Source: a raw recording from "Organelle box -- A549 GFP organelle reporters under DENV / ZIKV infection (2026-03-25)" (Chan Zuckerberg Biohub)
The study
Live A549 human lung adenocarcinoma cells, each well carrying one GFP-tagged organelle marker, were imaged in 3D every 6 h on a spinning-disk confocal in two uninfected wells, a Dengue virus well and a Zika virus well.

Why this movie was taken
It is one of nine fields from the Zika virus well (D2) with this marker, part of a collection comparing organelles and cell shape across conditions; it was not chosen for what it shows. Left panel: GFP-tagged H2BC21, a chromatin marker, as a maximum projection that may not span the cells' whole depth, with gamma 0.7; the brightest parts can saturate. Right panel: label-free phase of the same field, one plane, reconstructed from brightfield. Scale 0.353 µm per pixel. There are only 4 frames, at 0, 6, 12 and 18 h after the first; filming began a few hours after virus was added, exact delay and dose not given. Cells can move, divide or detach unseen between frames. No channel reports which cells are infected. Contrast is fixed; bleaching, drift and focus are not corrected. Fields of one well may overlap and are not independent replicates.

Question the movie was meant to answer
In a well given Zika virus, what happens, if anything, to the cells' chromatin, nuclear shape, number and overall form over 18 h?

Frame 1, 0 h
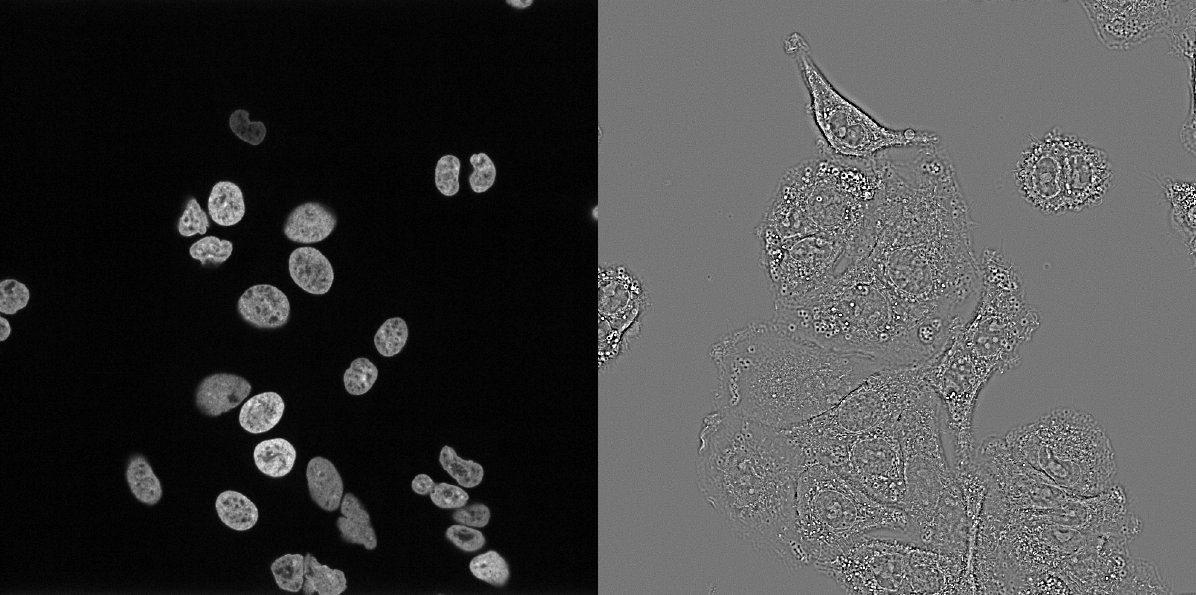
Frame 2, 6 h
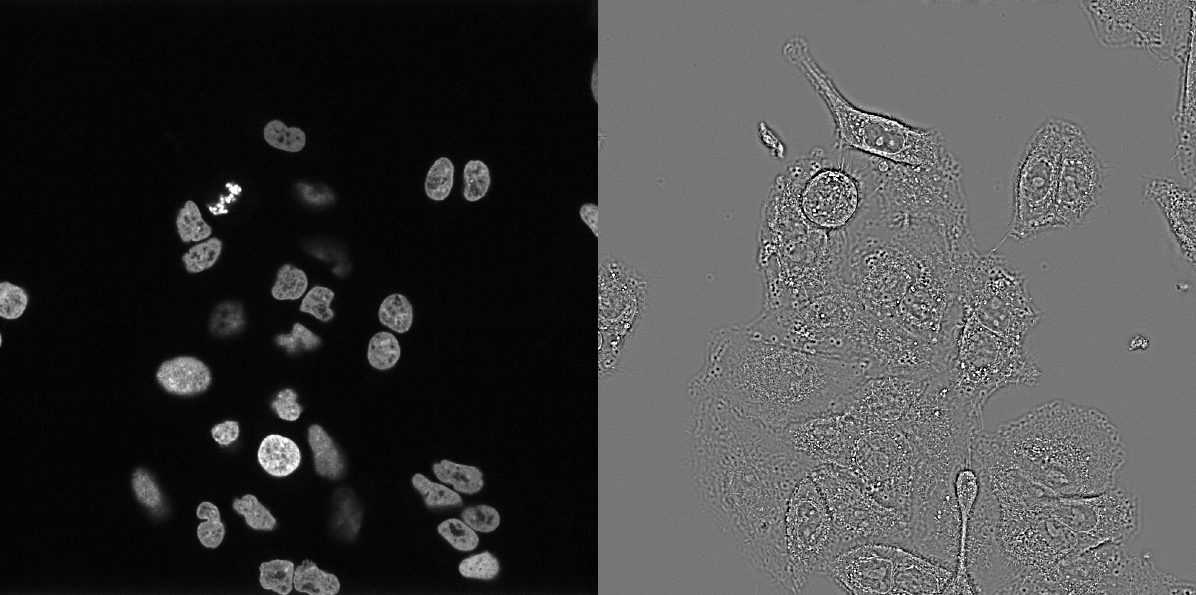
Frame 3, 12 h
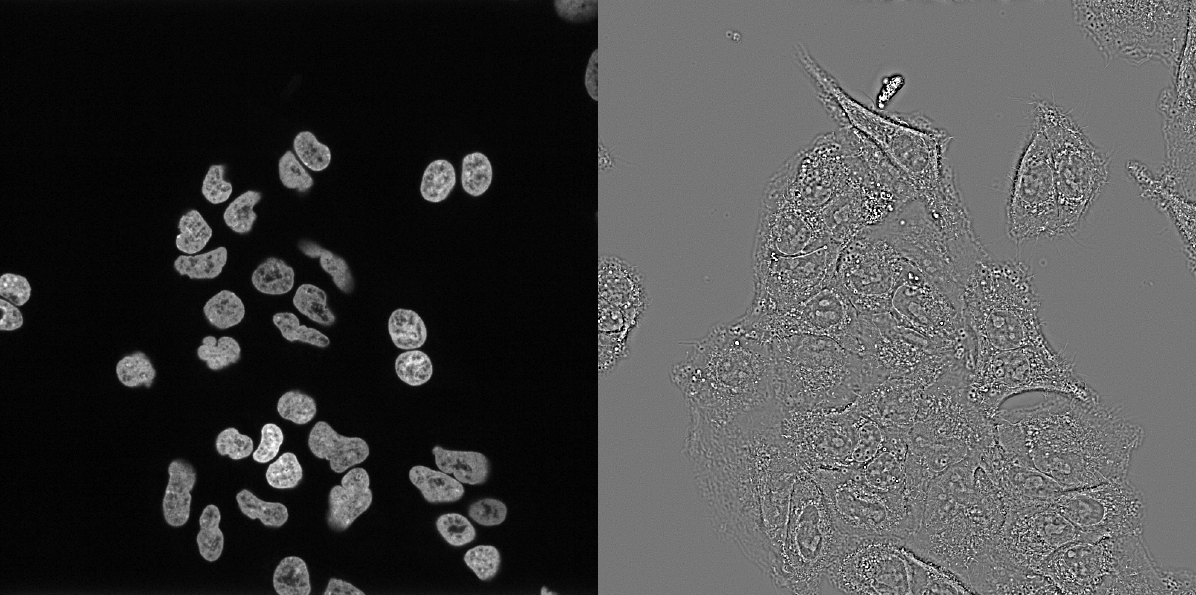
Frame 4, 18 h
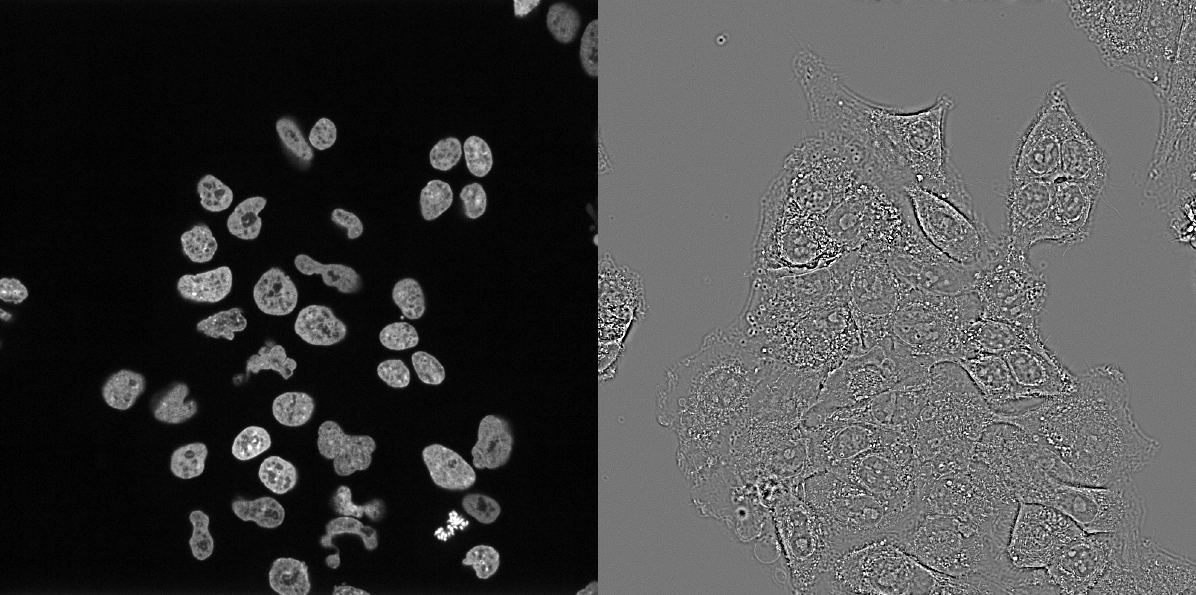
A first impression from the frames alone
One large nucleus goes from oval to waisted to multilobed without separating. Seen: an oval nucleus at 0 h is elongated and soft at 6 h, waisted at 12 h and multilobed at 18 h. It stays one object with textured, uncondensed chromatin. The notes record a histone signal about 1.5-fold higher by 12 h, then steady while a lobe was added. Inference: the last step is reshaping of an interphase nucleus, not division or apoptosis. Possible causes are cytoskeletal force, a weak lamina, mitotic slippage between frames, or a virus-remodelled perinuclear compartment. No channel separates these, and uninfected wells also hold lobed nuclei.

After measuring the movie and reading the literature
One large nucleus goes from oval to lobed
In a Zika-virus well, one large lung-cancer cell nucleus changed over 18 hours from a smooth oval to a several-lobed shape without visibly splitting; notched nuclei are about equally common in uninfected wells, and whether such changes happen more often after Zika is not settled.

What could not be tested comes first. Whether this is strictly one nucleus, whether it divided unseen, and whether its cell is infected all need a z-stack, dense frames and an infection label. A seam test for two abutting nuclei was tried and failed its positive control.

What is seen is one nucleus in four of four frames. A large, dim oval in the lower island grows from 198 to 271 µm², while solidity falls from 0.977 to 0.956, 0.910 and 0.898. One notch of 1.1 µm at 6 h becomes two of about 2 µm at 12 h and four of 0.8-2.7 µm at 18 h. By eye it is one connected body with uncondensed chromatin. Most of the change is present by 12 h. The 6 h frame is soft, so when the waist appeared is uncertain. Projection could hide overlap or tilt; defocus alone cannot explain three sharp, different outlines.

The histone figure is reproduced (390 to 596, then 595) but means little: focus recovery gives about 1.3-fold in five of six movies, and unrelated nuclei change 0.47- to 3.32-fold.

The reader's inference of interphase reshaping between 12 and 18 h is reasonable, because area, signal and position are steady. It does not cover the 6 to 12 h step, where a failed mitosis would fit.

Is it viral? Static notched objects are as frequent without virus: 24/124 in two Zika fields, 33/180 in three uninfected fields, 6/47 in one Dengue field (p=0.88 Zika against uninfected). One uninfected field contains tracked analogues. The dynamic count leans the other way: automatic smooth-to-lobed drops are 8/45 Zika, 2/54 uninfected and 1/26 Dengue (Zika against uninfected p=0.040). My visual check, not truly blind, leaves 4/45 against 1 or 2 of 54 (p=0.17 or 0.41), all four in this field and none of 21 in the other Zika field. With one well per virus and nuclei not independent, a Zika effect is neither shown nor excluded. The touching neighbour's stronger break-up may point to something local to this island, but that is inference.

The record has no paper. Interphase protrusions have been filmed in H2B-GFP HeLa cells, and dysmorphic nuclei are known in A549. Zika compartments lie beside the A549 nucleus, but the passages read do not report lobing. I judge this most likely ordinary cancer-cell nuclear dysmorphia (about 55%), with hidden mitotic failure (20%) and an unresolved pair (13%) the main rivals.

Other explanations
1. Unseen failed or slipped mitosis between 6 and 12 h: about 20%. For: large area, most change in one gap, a broken-up neighbour with a satellite piece at 18 h. Against: no condensed frame; growth from 198 to 252 µm² looks gradual. Untestable at 6 h spacing.
2. Two abutting or overlapping nuclei in a maximum projection: about 13%, raised because my seam test failed its positive control. For: 252-271 µm² is about 1.7-1.8 times the field median. Against: by eye no seam, while several real pairs show one.
3. Zika replication compartment or cytoskeletal cage pressing on the nucleus: about 8%. For: such structures lie beside the nucleus in Zika-infected A549; higher unreviewed dynamic count in Zika fields (p=0.040). Against: static frequency equal (p=0.88), 0/21 after visual check in the other Zika field, no distinct body in the notches in phase (one plane only), no infection channel.
4. Focus or projection artefact alone: about 4%. Focus softens 6 h, and a tilted nucleus could look different in projection; but 0, 12 and 18 h are sharp and their outlines differ.
5. Apoptosis: not supported through 18 h, chromatin is uncondensed.

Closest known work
Nearest opened: PMC2851613 (opened in passages), H2B-GFP HeLa time-lapse with hydroxyurea: 43% (147/344) of nuclear buds arose long after an apparently normal mitosis, typically by protrusion of the interphase nucleus; multipolar mitoses often gave multinucleated cells. Same: an H2B nucleus changes outline in interphase. Differs: HeLa, drug, 20 min frames, buds rather than broad lobes. Left as new: one A549 example in a Zika well, no mechanism.
PMC11647624 (opened in passages): perinuclear vimentin causes crumpled or lobulated nuclei in MDA-MB-231, and dysmorphia in A549 after TGFβ. Same cell line and phenotype. Differs: fixed cells, TGFβ, no virus.
PMC10308086 (opened in passages): excess lamina area permits highly deformed nuclei at constant volume. Differs: model.
PMC13761373 (opened in passages): nuclear blebs typically form within 12 h of mitotic exit; cites multilobulated nuclei from mitotic failure. Differs: blebs, not broad lobes; its methods list MEFs.
PMC13288479 (opened in passages): Zika and West Nile vesicles cluster on one side of the nucleus in a microtubule and vimentin cage in A549. Differs: no lobed nuclei in the passages read.
PMC10754076 and PMC13517270, opened in passages: perinuclear Zika compartments; no lobed nuclei in the passages read.
PMC5180086 and PMC9093132 (abstracts only): Zika mitotic defects in neural progenitors.
PMC13327547 and PMC12863304 (abstracts only): lobular or aberrant nuclei from progerin or paclitaxel.

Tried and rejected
- Static counts by solidity and notches: do not separate Zika from uninfected; touching pairs and a few mitoses contaminate all conditions.
- Seam-intensity test for two abutting nuclei: failed its positive control, so discarded.
- Automatic tracked solidity drops: nominally more in Zika (p=0.040); visual check removes the significance. Several tests were run with no multiple-test correction. The detector also missed the uninfected (130,208) case found earlier, and the 6 h focus dip affects it.
- 1.5-fold GFP rise as DNA synthesis: rejected.
- Automatic tracking of the focal nucleus at 0 h failed by merging with its neighbour; a hand-seeded watershed was used.
- Looking in phase for a body in the notches: none distinct; no positive control, so weak.
- Search for the known Zika replication-factory ultrastructure paper: not retrieved, not used.

